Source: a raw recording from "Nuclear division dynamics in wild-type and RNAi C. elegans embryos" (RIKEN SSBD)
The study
A collection of 3D time-lapse DIC recordings of early C. elegans embryos, either wild type or with one gene silenced by RNAi, made to measure nuclear division dynamics.

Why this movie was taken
It is one of several wild-type (N2) recordings in the collection, with no gene silenced; it was not selected for any particular event and may be uneventful. Imaging is label-free: there is no fluorescent marker, and the grey relief comes from differences in optical path through the specimen, so brightness does not report any molecule. The six panels are six focal planes of the same embryo, 3.5 µm apart, in reading order (top row left to right, then bottom row). They are not six embryos or successive times, and a nucleus can pass from one panel to the next. Scale is 0.158 µm per pixel. There are 180 frames, 40 s apart, from 0 to 119.3 min; time since fertilisation is not recorded and anterior is not marked. Each frame was shrunk and divided by its median brightness, so overall brightness changes between frames cannot be interpreted. Eighteen frames are missing from this copy and appear black; events between planes or during gaps can be missed.

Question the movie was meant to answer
When and where do nuclei divide in an unperturbed early embryo, and how do their number, position and timing change over the recording?

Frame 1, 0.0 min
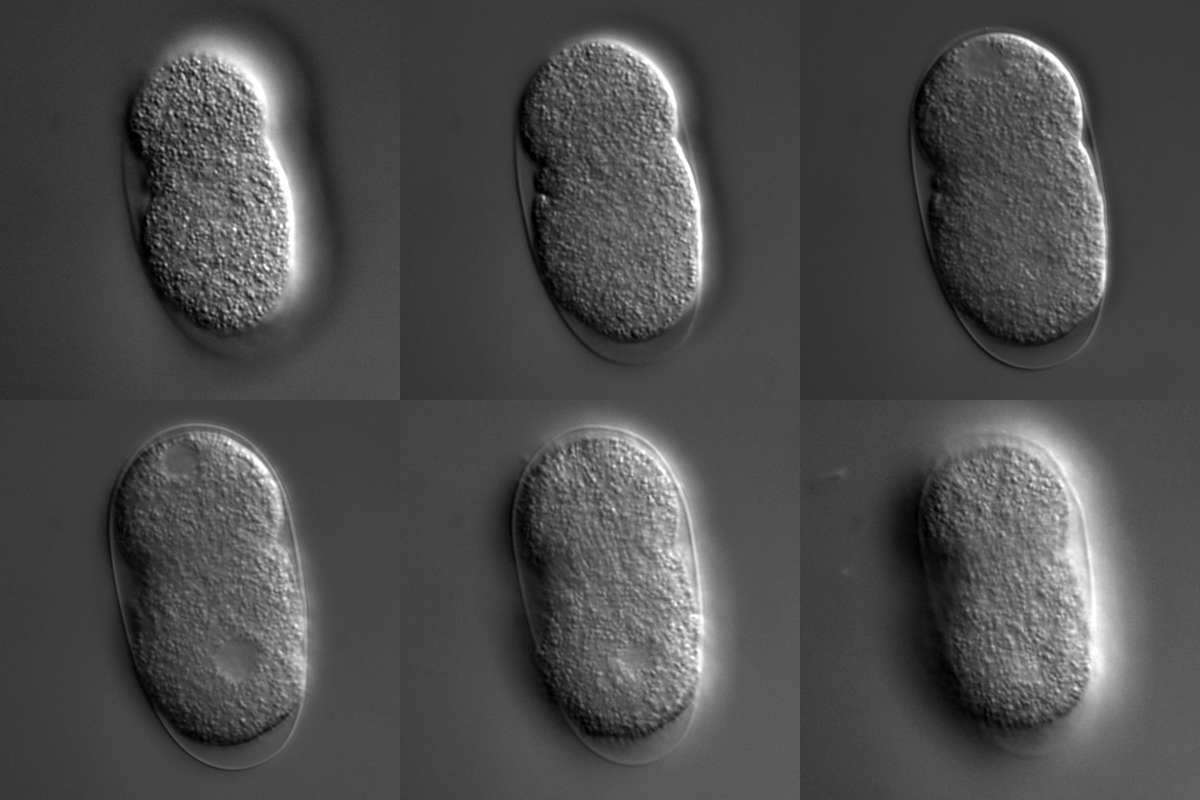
This is a *C. elegans* embryo inside its eggshell, its cytoplasm packed with yolk granules. Nuclei exclude these granules, so in DIC they appear as smooth discs, while spindles and centrosomes leave less sharply bounded clearings. In other wild-type embryos, the sperm-derived centrosomes trigger cortical actomyosin flow toward the future anterior, and PAR proteins then polarise the zygote. The maternal pronucleus migrates to the paternal one, the joined pair centres and rotates, and a posteriorly displaced spindle gives a larger AB and a smaller P1. Later divisions are fast and asynchronous between lineages. Because no gene is silenced, this recording gives a baseline for when and where nuclei divide.

The embryo is most likely a single-cell zygote at pseudocleavage, when anterior cortical contractility makes a transient furrow. The constriction indents both flanks, yet continuous granular cytoplasm crosses the waist and no dividing membrane is visible in the middle planes. A small nucleus, about 4 µm across, hugs one pole; this is where the paternal pronucleus usually sits, held near the posterior cortex with its centrosomes. A larger one, about 6 µm across, lies inside the opposite half and is probably the maternal pronucleus. That would make the small-nucleus end posterior. An unfinished first cytokinesis could look similar; regression of the furrow and meeting of the nuclei would rule it out.

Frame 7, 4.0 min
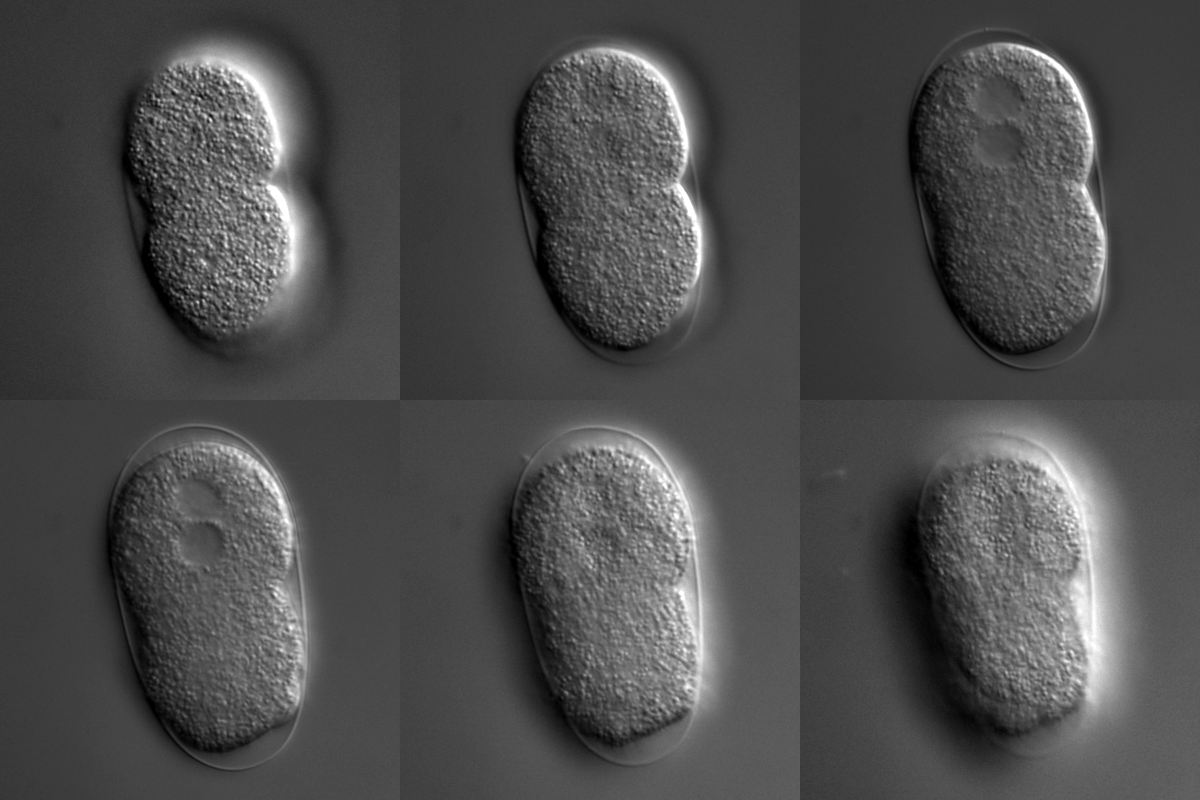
The zygote's two pronuclei have met, because the one from the far half crossed the pseudocleavage waist and now lies beside the other. It advanced slowly at first, roughly 7 µm over the first 2.7 min, then covered about 12 µm in the next 1.3 min, while its partner moved inward only about 7 µm over the whole interval.

This asymmetry fits the traveller being the maternal pronucleus, so the end where the pair meets is posterior. In other wild-type embryos, a slow phase is followed by a fast one in which the maternal pronucleus and the sperm-derived asters pull on each other (PMC5838244), with dynein moving it along microtubules, and meeting likewise occurs in the posterior half. The late acceleration fits microtubule capture, though neither dynein nor microtubules are visible here.

The furrow deepened, shifted anteriorly, then relaxed on one flank by 4.0 min while staying notched on the other. A nucleus passing through the waist rules out completed cytokinesis, and the partial regression supports pseudocleavage.

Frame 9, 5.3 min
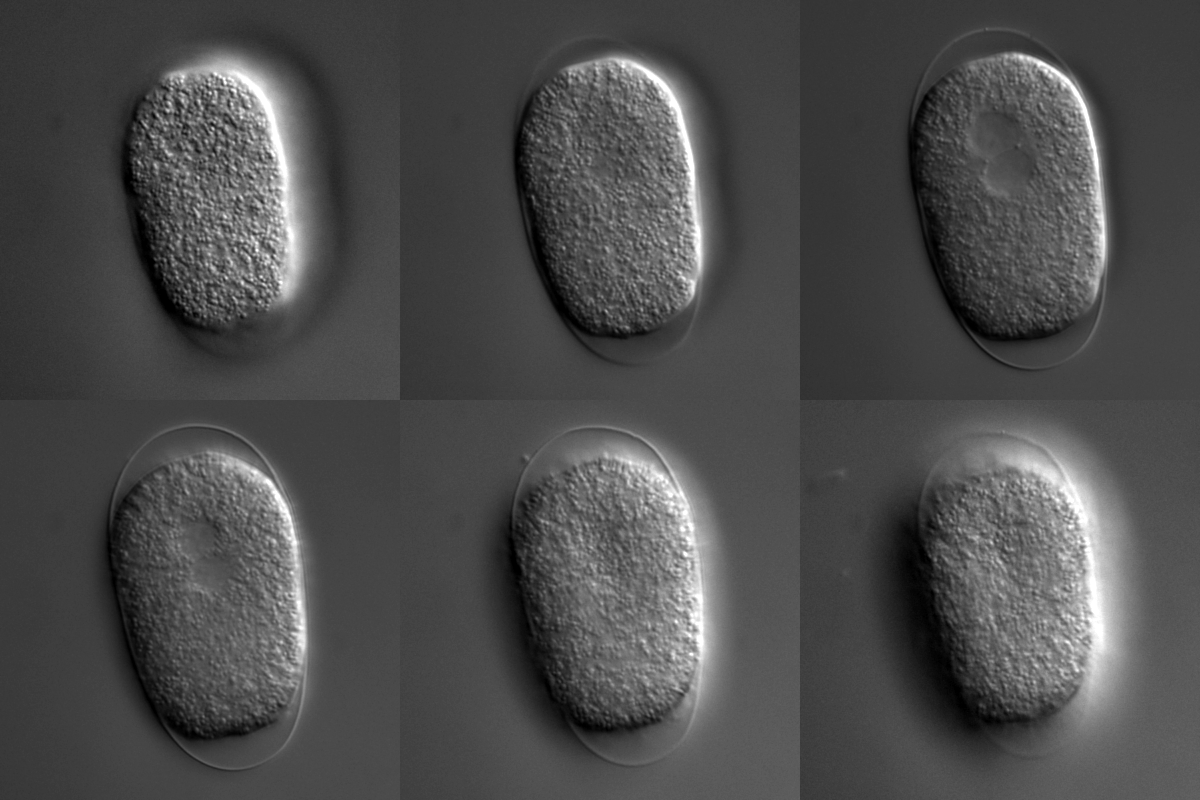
The zygote's joined pronuclei are now being carried toward the cell centre as one unit, the start of centration. They still sat apart as two round discs at 4.0 min; by 5.3 min they press together inside a shared granule-free clearing whose midpoint has moved roughly 4–5 µm anteriorly, though it remains in the posterior half. Their line of contact has tilted only slightly, so rotation is not yet established. In other wild-type embryos, dynein pulling on microtubules of the centrosome pair drives both movements; neither is resolved here. The pair also became less distinct in one mid-plane while staying clear in its neighbour, suggesting a small shift in depth.

The pseudocleavage furrow had nearly disappeared by 4.7 min and was gone by 5.3 min, leaving one undivided cell and confirming the earlier reading. Cortical contractility is probably relaxing at the waist. The cell has meanwhile withdrawn from both ends of the eggshell and become blunter, so tension has probably been redistributed rather than lost. No nuclear division has begun.

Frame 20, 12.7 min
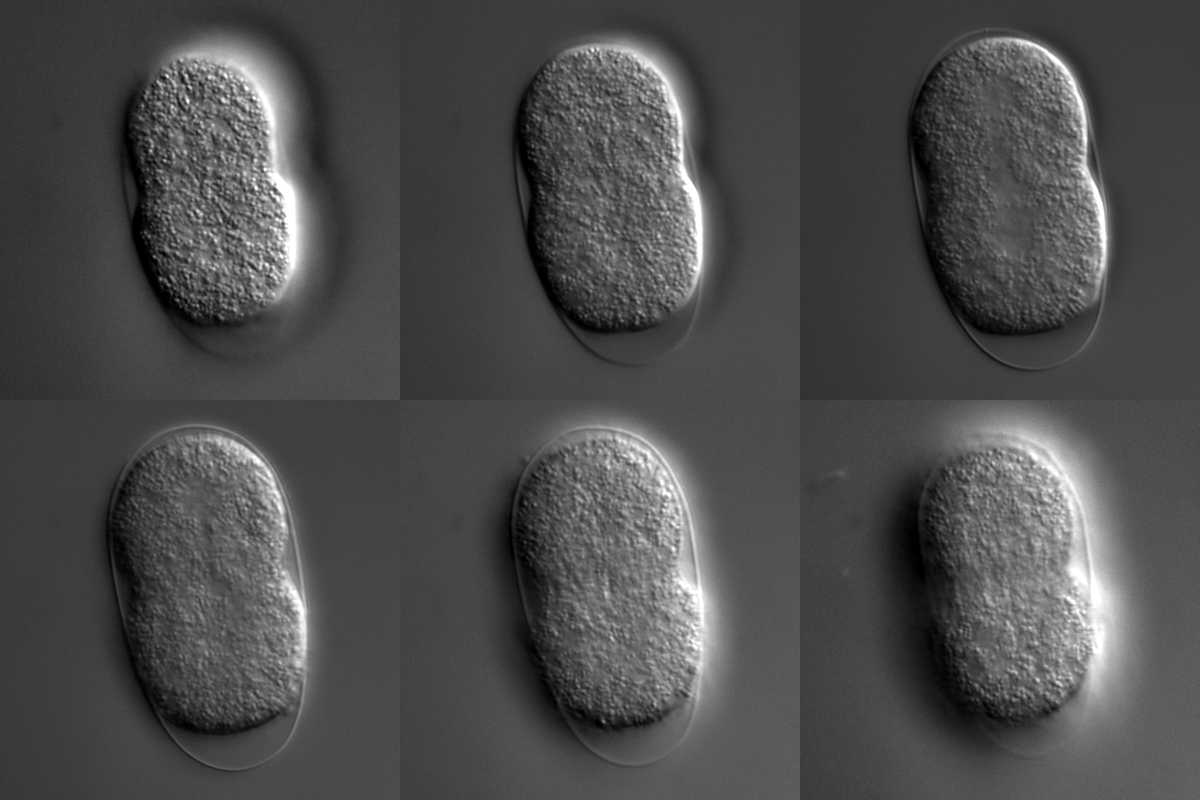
The zygote has completed centration, lost its pronuclear envelopes, and begun its first cytokinesis. The joined pronuclei reach mid-length by about 8.0 min. Their sharp, granule-free outlines are gone by 9.3 min, consistent with envelope breakdown and mitotic entry. A smaller, diffuse clearing replaces them, then stretches along the long axis by 11.3 min. This is probably the spindle, already rotated and entering anaphase, although chromosomes and centrosomes are not resolved.

By 12.7 min a clearing lies in each half, about 20 µm apart, and their midpoint sits posterior of cell centre. That fits stronger posterior pulling, which in other wild-type embryos is cortical dynein recruited by GPR-1/2 and LIN-5.

A furrow now indents both flanks. Unlike the pseudocleavage furrow, it lies between separated clearings, so spindle signals probably activate RhoA and actomyosin here. Granular cytoplasm still crosses the waist, so division is incomplete. The future P1 half looks only slightly smaller, and the cell has pushed up against the posterior eggshell.

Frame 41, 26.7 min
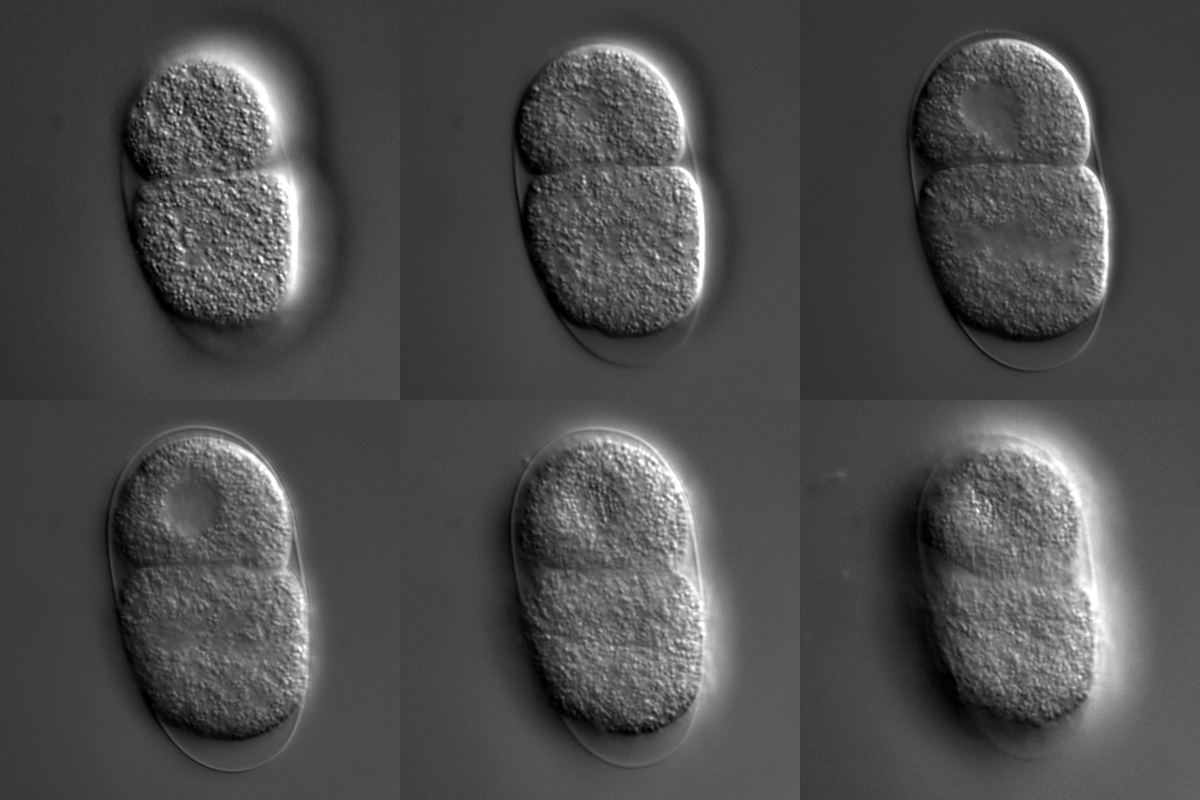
The embryo is now at the two-cell stage and AB has entered mitosis ahead of P1. By 14.7 min a membrane crosses the middle planes. Round nuclei are clear in both daughters by 17.3 min, then enlarge, and AB's moves from near the partition to its cell centre.

AB's nucleus is still intact at 24.0 min. By 26.7 min its outline has given way to a diffuse clearing lying across most of the cell's width, probably a transverse spindle near metaphase or early anaphase; chromosomes are unresolved and no furrow is visible. AB has become boxier, and its boundary, bowed into P1 at 24.0 min, has flattened, probably reflecting mitotic cortical tension.

P1 keeps a large nucleus whose clearing is angular in one plane, perhaps from flanking centrosomes in prophase. P1 is now plainly smaller (about 20 versus 27 µm long), and with AB's lead this supports the assigned polarity. In other embryos, AB's enrichment in mitotic activators such as PLK-1 and P1's stronger replication checkpoint create this delay (PMC7972452).

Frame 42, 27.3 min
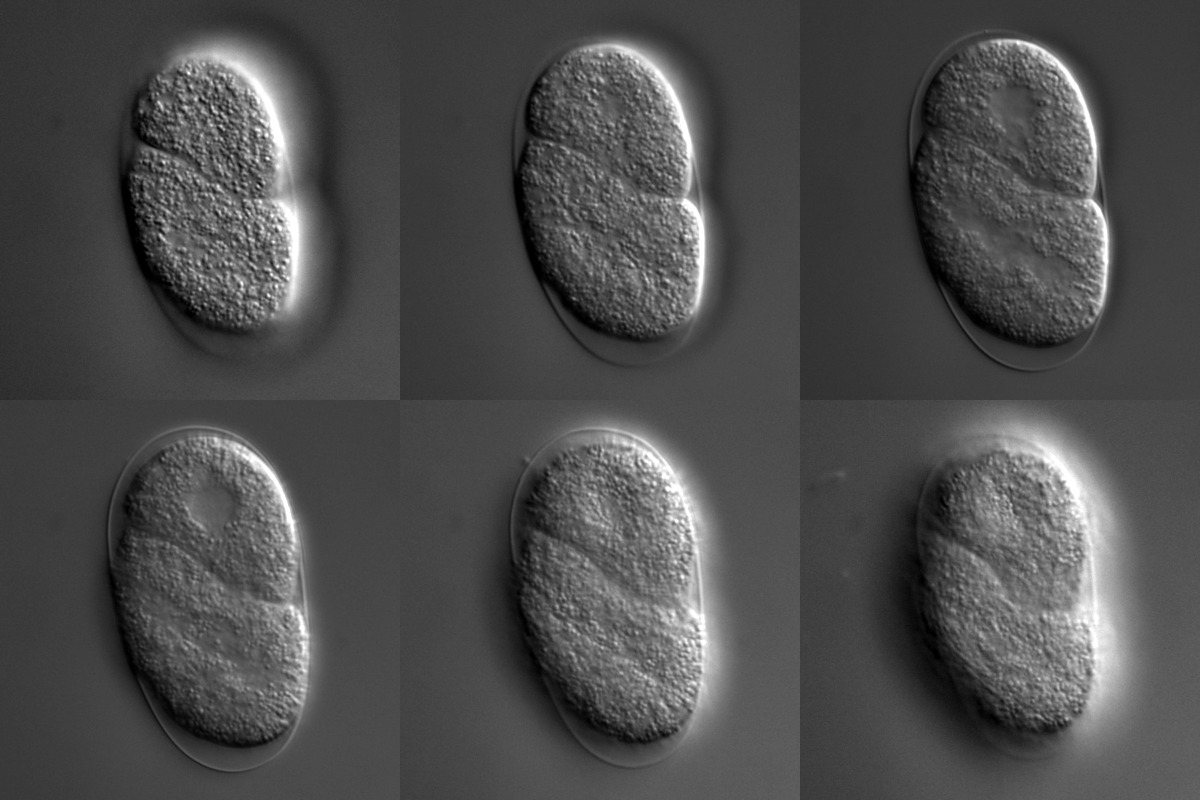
AB's mitotic spindle has skewed within 40 s, and the two cells have sheared past each other. AB's diffuse clearing, nearly transverse at 26.7 min, now runs obliquely, and the AB–P1 boundary tilts by roughly 20–25° in the mid-planes. On one flank AB has slid about 5 µm posteriorly beside P1; on the other, P1 has slid a similar distance anteriorly. The tilt appears at every depth while the eggshell stays put, so the embryo has not simply turned.

This is probably anaphase elongation: a transverse spindle outgrows the eggshell's width and must slant. In other embryos, this skew places ABp posteriorly and helps set the dorsoventral axis. If so, the flank where AB advanced is future dorsal, and the opposite flank ventral. No AB furrow is convincing yet.

P1's nuclear clearing has shifted about 3 µm toward the presumed ventral flank and become more angular, suggesting late prophase or approaching envelope breakdown, still behind AB.

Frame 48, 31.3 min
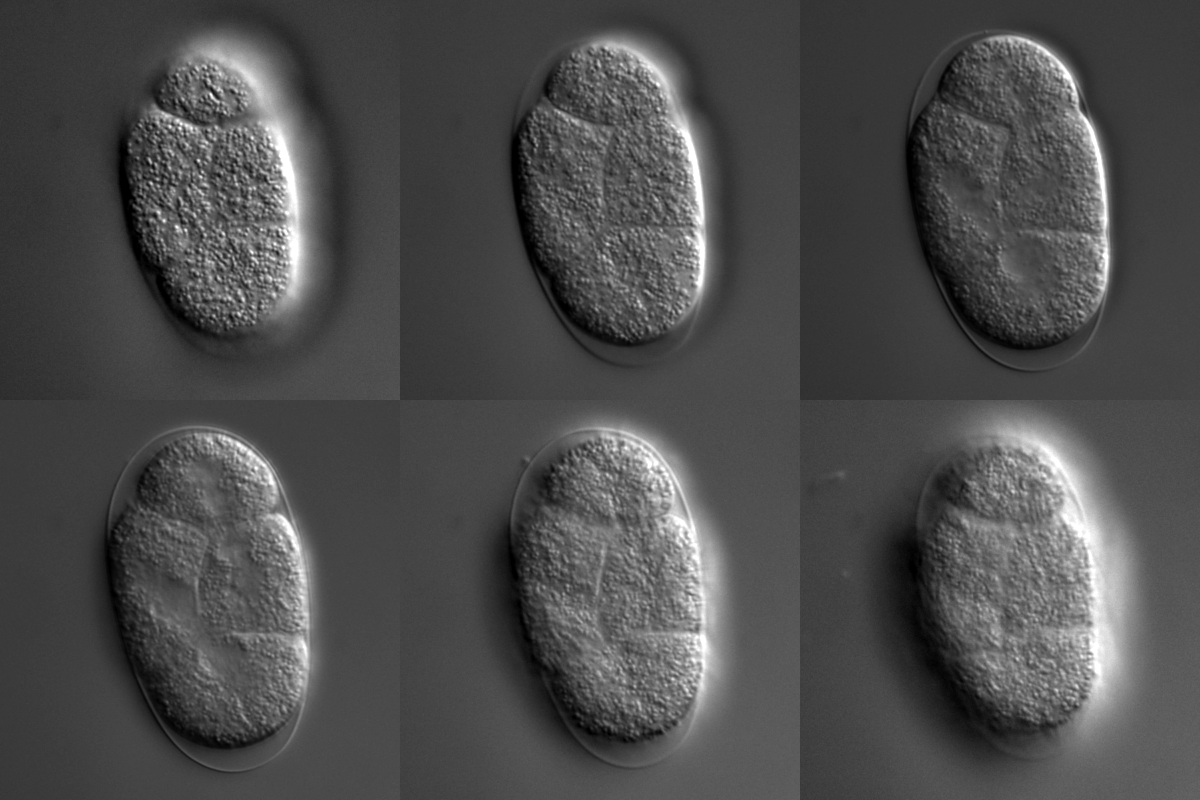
The embryo has passed through AB division and is completing P1 division, forming the four-cell diamond. AB's slanted spindle drives one daughter farther posteriorly along the presumed dorsal flank. A furrow notches that flank by 28.7 min, and a membrane reaches the P1 boundary by about 30.0 min, separating anterior ABa from dorsal ABp. This supports the earlier axis assignment.

P1's round nuclear outline is lost around 28.0–28.7 min, probably at envelope breakdown, and a longitudinal clearing follows. By 31.3 min its furrow separates a small posterior P2 from a larger ventral EMS in the outer plane, but cytoplasm still appears continuous in the middle planes. P1's furrow therefore trails AB's by roughly 2–2.7 min.

Rounded clearings in ABa and ABp are probably re-forming nuclei. ABp now touches P2 and EMS, while EMS lies between P2 and ABa. In other embryos, P2 uses these contacts to signal through Notch to ABp and Wnt to EMS; neither signal is visible here.

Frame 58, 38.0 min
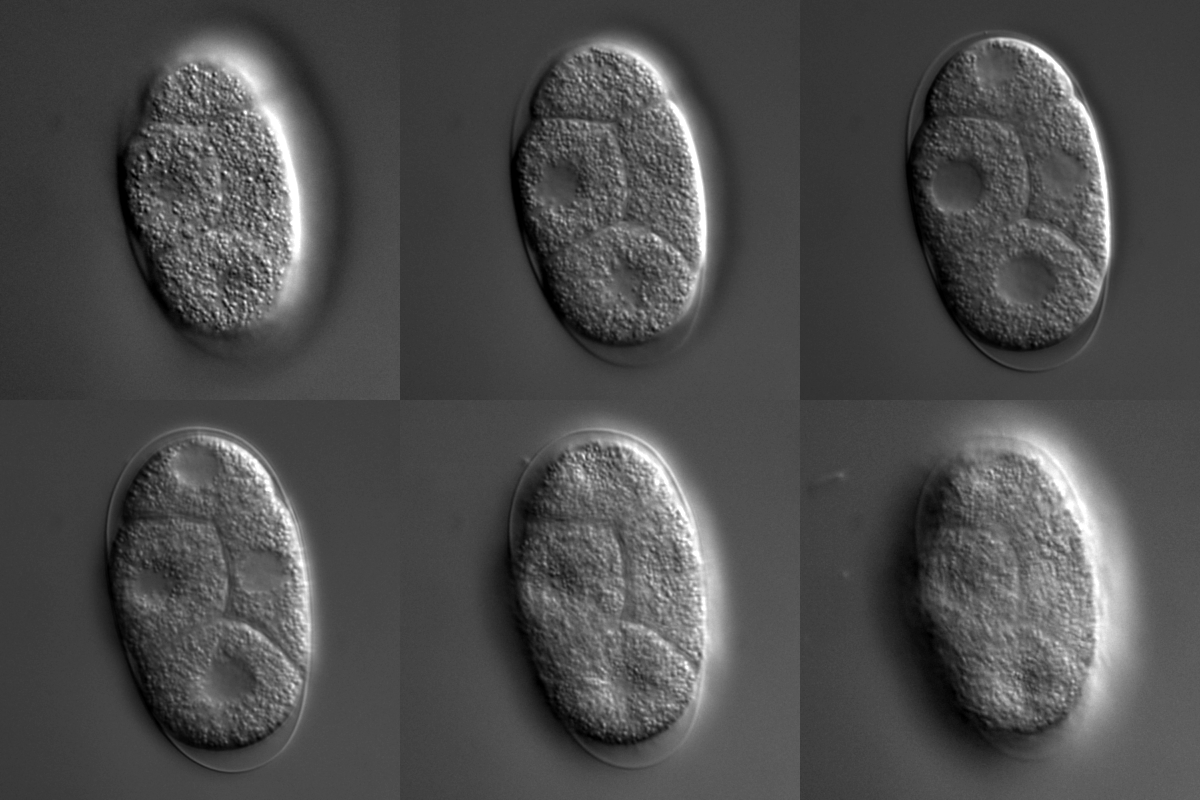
The embryo is now in four-cell interphase: no nucleus divides, and all four re-form and grow. Nuclei are recognisable in ABa, ABp, EMS and P2 by about 34.7 min. By 38.0 min those of ABa and ABp are about 7–8 µm across, while P2's is smaller and EMS's less sharply bounded. In P1's daughters, two separated nuclei replace the clearing that bridged the waist, so P1 division has probably finished, although the P2–EMS membrane is hard to follow in the middle planes.

The cells also redistribute tension. Their angular contacts last until about 36 min; by 38.0 min ABa domes and ABp bulges into EMS, and P2's flank notches flatten. A curved interface usually bows toward the softer or lower-pressure cell, so the AB daughters are probably stiffening ahead of mitosis, or EMS and P2 are relaxing after cytokinesis. The larger AB nuclei fit their earlier start, but both nuclei look intact, so mitotic entry is not established.

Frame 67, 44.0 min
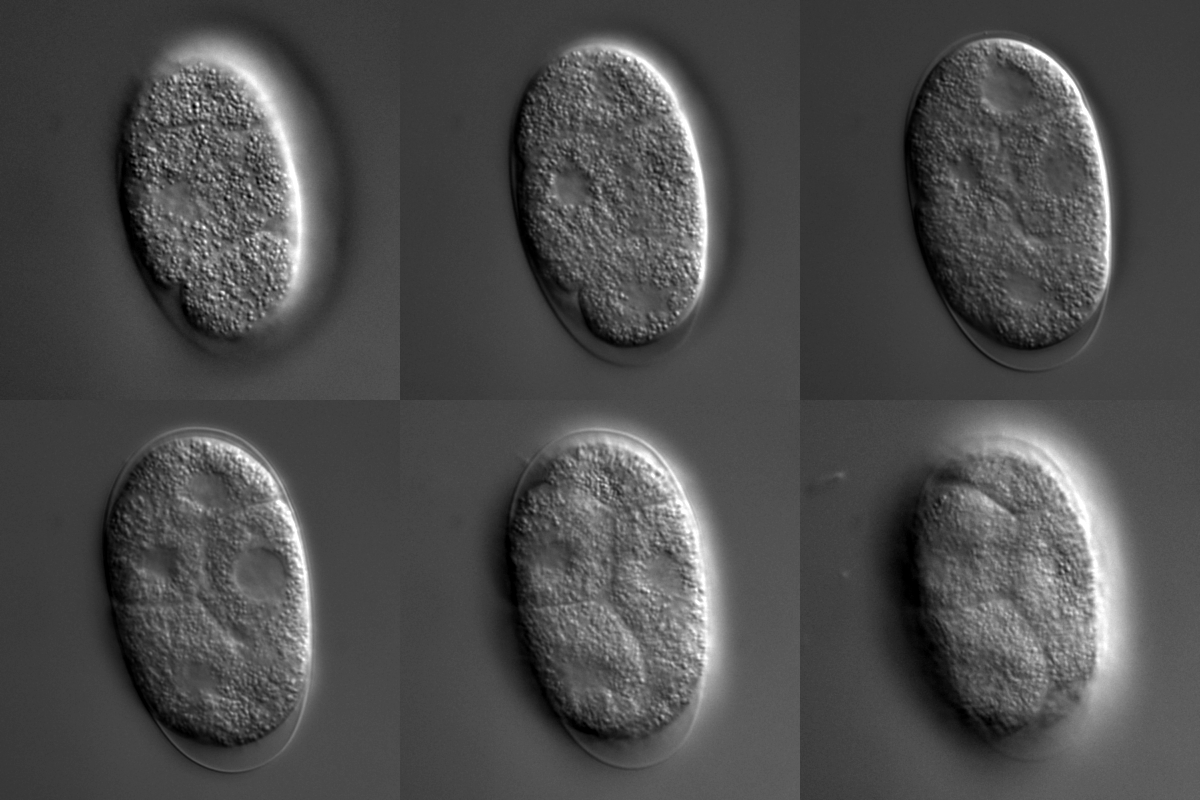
ABa and ABp have divided almost synchronously along the optical axis, moving the embryo toward six cells while EMS and P2 remain in interphase or early prophase. Both AB daughters still have round nuclei at 38.7 min. By 40.0 min these become diffuse, probably through envelope breakdown, and both cells then round up against a yielding EMS. This supports mitotic stiffening rather than EMS/P2 relaxation alone.

At 44.0 min each cell has paired clearings, in shallow and deep planes, probably separated chromosome sets or re-forming nuclei. The cleavage planes lie nearly face-on, so completed cytokinesis cannot be confirmed.

Between 42.7 and 44.0 min the daughters also skew: the ABa–ABp boundary lies roughly 10 µm farther anterior in the first planes than in the last. In other embryos, chiral actomyosin flows shift the left daughters anteriorly, so the first planes are probably left. EMS's crisp nucleus and P2's intact one show that the AB lineage still leads.

